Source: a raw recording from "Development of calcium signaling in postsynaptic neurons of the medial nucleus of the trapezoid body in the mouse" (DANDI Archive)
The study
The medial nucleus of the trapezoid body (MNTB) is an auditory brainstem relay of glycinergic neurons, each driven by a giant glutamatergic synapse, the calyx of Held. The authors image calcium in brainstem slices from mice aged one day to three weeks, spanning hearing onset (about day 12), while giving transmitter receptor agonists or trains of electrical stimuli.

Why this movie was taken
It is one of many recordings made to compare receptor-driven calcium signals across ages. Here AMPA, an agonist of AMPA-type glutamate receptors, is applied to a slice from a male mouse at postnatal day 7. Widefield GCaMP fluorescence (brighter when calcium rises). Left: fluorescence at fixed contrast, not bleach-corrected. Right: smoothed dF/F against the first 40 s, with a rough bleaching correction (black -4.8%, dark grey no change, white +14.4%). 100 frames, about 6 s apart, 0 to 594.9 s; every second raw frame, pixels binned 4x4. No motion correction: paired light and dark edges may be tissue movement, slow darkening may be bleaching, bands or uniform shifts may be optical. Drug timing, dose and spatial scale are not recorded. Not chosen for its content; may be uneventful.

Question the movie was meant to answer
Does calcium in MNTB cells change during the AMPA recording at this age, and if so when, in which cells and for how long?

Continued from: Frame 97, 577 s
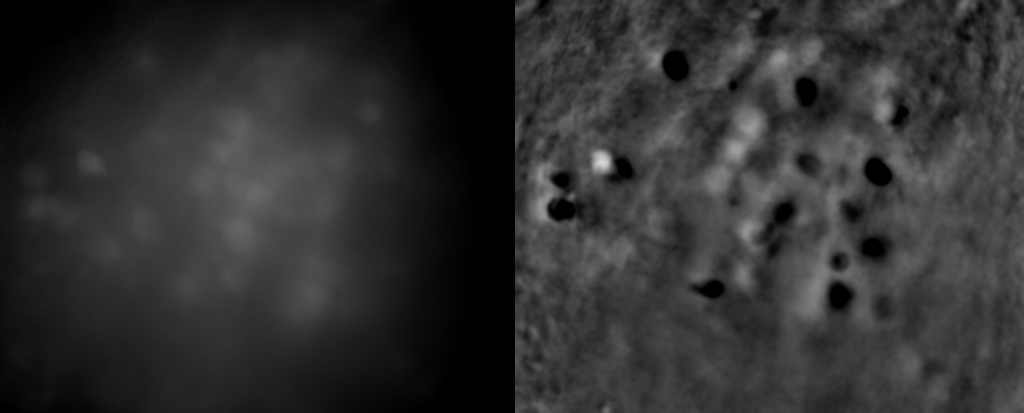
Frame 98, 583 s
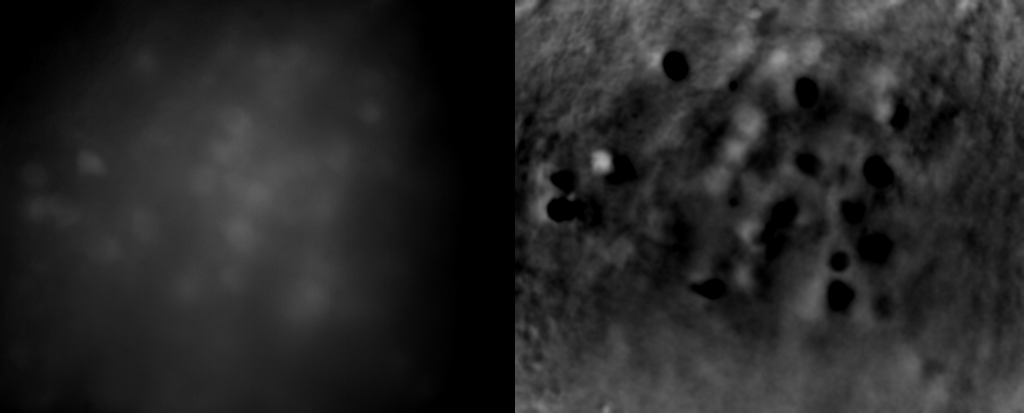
The MNTB neurons show no new calcium event in this 6 s step. A broad band across the middle of the slice dims, taking in the neuron group and the cell-sparse tissue beside it, while the tissue on both sides of the band lightens. This roughly reverses the previous step, when the margins darkened and the centre held, so it supports a shifting illumination or optical profile rather than calcium leaving the neurons. Calcium clearance would follow somata and dendrites, not a band that ignores them.

The dark somata within the band look larger and more solid, including the two that probably lost their GCaMP and the small soma beside the brightest round one. Their dimmer margins have probably dropped below the display limit, so neither swelling nor further indicator loss is shown. The blurred inner-side neurons dim slightly with the band but still look lighter than their surroundings, an offset that movement and focus largely explain.

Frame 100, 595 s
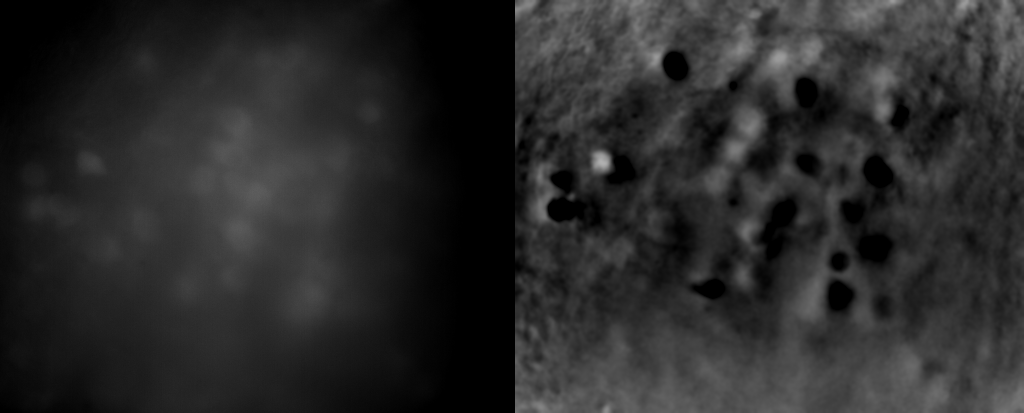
The MNTB neurons end the recording with no new calcium event. The band of dimmer tissue lightens slightly by 595 s, in cell-sparse areas as well as around somata, so this is again probably optical. Neither faded soma returns.

Calcium does therefore appear to change at this age: a subset of neurons rises between 138 and 144 s, most central neurons join by 150 s, and most stand out furthest from their surroundings by about 162 s. The total signal peaks later, at 168-174 s, because the haze is still rising. The earliest somata recover within about 25-60 s, while an inner-side neuron takes minutes. This speed and spread fit AMPA depolarizing many cells directly, although drug timing is unknown. The light inner-side patches left at the end come largely from a slice displaced by nearly half a soma width and refocused: followed through the drift, the strongest responder there was back to its earlier contrast by about 420 s. Several sharply focused somata never show a clear rise and end well below baseline; bleaching and displacement could hide small responses, so they cannot be called insensitive to AMPA.

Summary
In the MNTB, each glycinergic neuron is driven by one calyx of Held, whose glutamate opens postsynaptic AMPA receptors. Applied AMPA bypasses the calyx and should depolarize the neurons directly. Calcium would then enter through voltage-gated channels, perhaps also GluA2-lacking AMPA receptors, until pumps, exchangers and buffers restore baseline.

Apart from one neuron's brief transient at 48-60 s, the neurons stay quiet for about 140 s while the slice drifts. A few then brighten between 138 and 144 s and most central neurons join by 150 s. Most stand out furthest from their surroundings by about 162 s. The haze rises more slowly, through neuropil calcium, scattered light or optical change, and carries the total signal to its peak at 168-174 s. The earliest somata recover within about a minute; inner-side neurons take minutes.

One soma fades abruptly from about 180 s and is gone by 210 s. A second fades just as abruptly from about 350 s. Neither had shown a calcium rise. Other sharp somata blur gradually, so lost GCaMP fits these two better than focus drift. Late slice-wide shifts are probably optical.

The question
Yes for when and which cells, partly for how long. Calcium very probably rises in the central MNTB neurons: onset is 138-144 s and recruitment is broad by 150 s. The gain is confined to separate cells and remains when slice movement is allowed for. The upper-middle soma and one cluster cell are back to their earlier contrast by 168 s, the rounded and small somata by about 204 s, and a strong inner-side responder by about 420 s, although bleaching and defocus make such returns look earlier. Light inner-side patches left at 595 s come largely from displacement and refocusing. Several sharp somata, including the outlying oval one, show no clear rise, but they cannot be called insensitive. Drug timing is not recorded, so the link to AMPA is inferred. Two other AMPA recordings at this age brighten at a similar time, which supports it. A slice-wide rise near this time also occurs with DHPG at day 21, so the haze is not specific to AMPA.

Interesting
1. Two somata lose their fluorescence within tens of seconds, 170 s apart, without having responded. This could be membrane rupture of neurons already injured by slicing, light damage, or falling resting calcium; AMPA overload is not supported by their own signal. Confidence in lost GCaMP is moderate, in its cause low. Test with a calcium-insensitive co-label, a membrane-impermeant death dye and z-stacks, with and without AMPA.

2. Sharp somata divide into two groups: the upper-middle, rounded and small somata respond early and briefly, while most of those standing out strongest at rest show no clear rise. In neonatal cortical slices, GCaMP-filled, calcium-loaded neurons are abundant at the surface and do not join evoked activity [PMC11232372]; the silent somata here may be similar. Confidence in the pattern is moderate, in the cause low. Test with two-photon imaging across depths, a death dye and a high-potassium challenge.

3. Neurons begin and decline at different times: the early upper-middle soma is falling while inner-side cells still climb. This could reflect drug access, receptor desensitization or different buffering and clearance. Confidence in the timing is moderate, in the cause low. Test with rapid local AMPA and faster imaging, adding cyclothiazide to limit desensitization, and blockers of GluA2-lacking receptors or calcium channels.

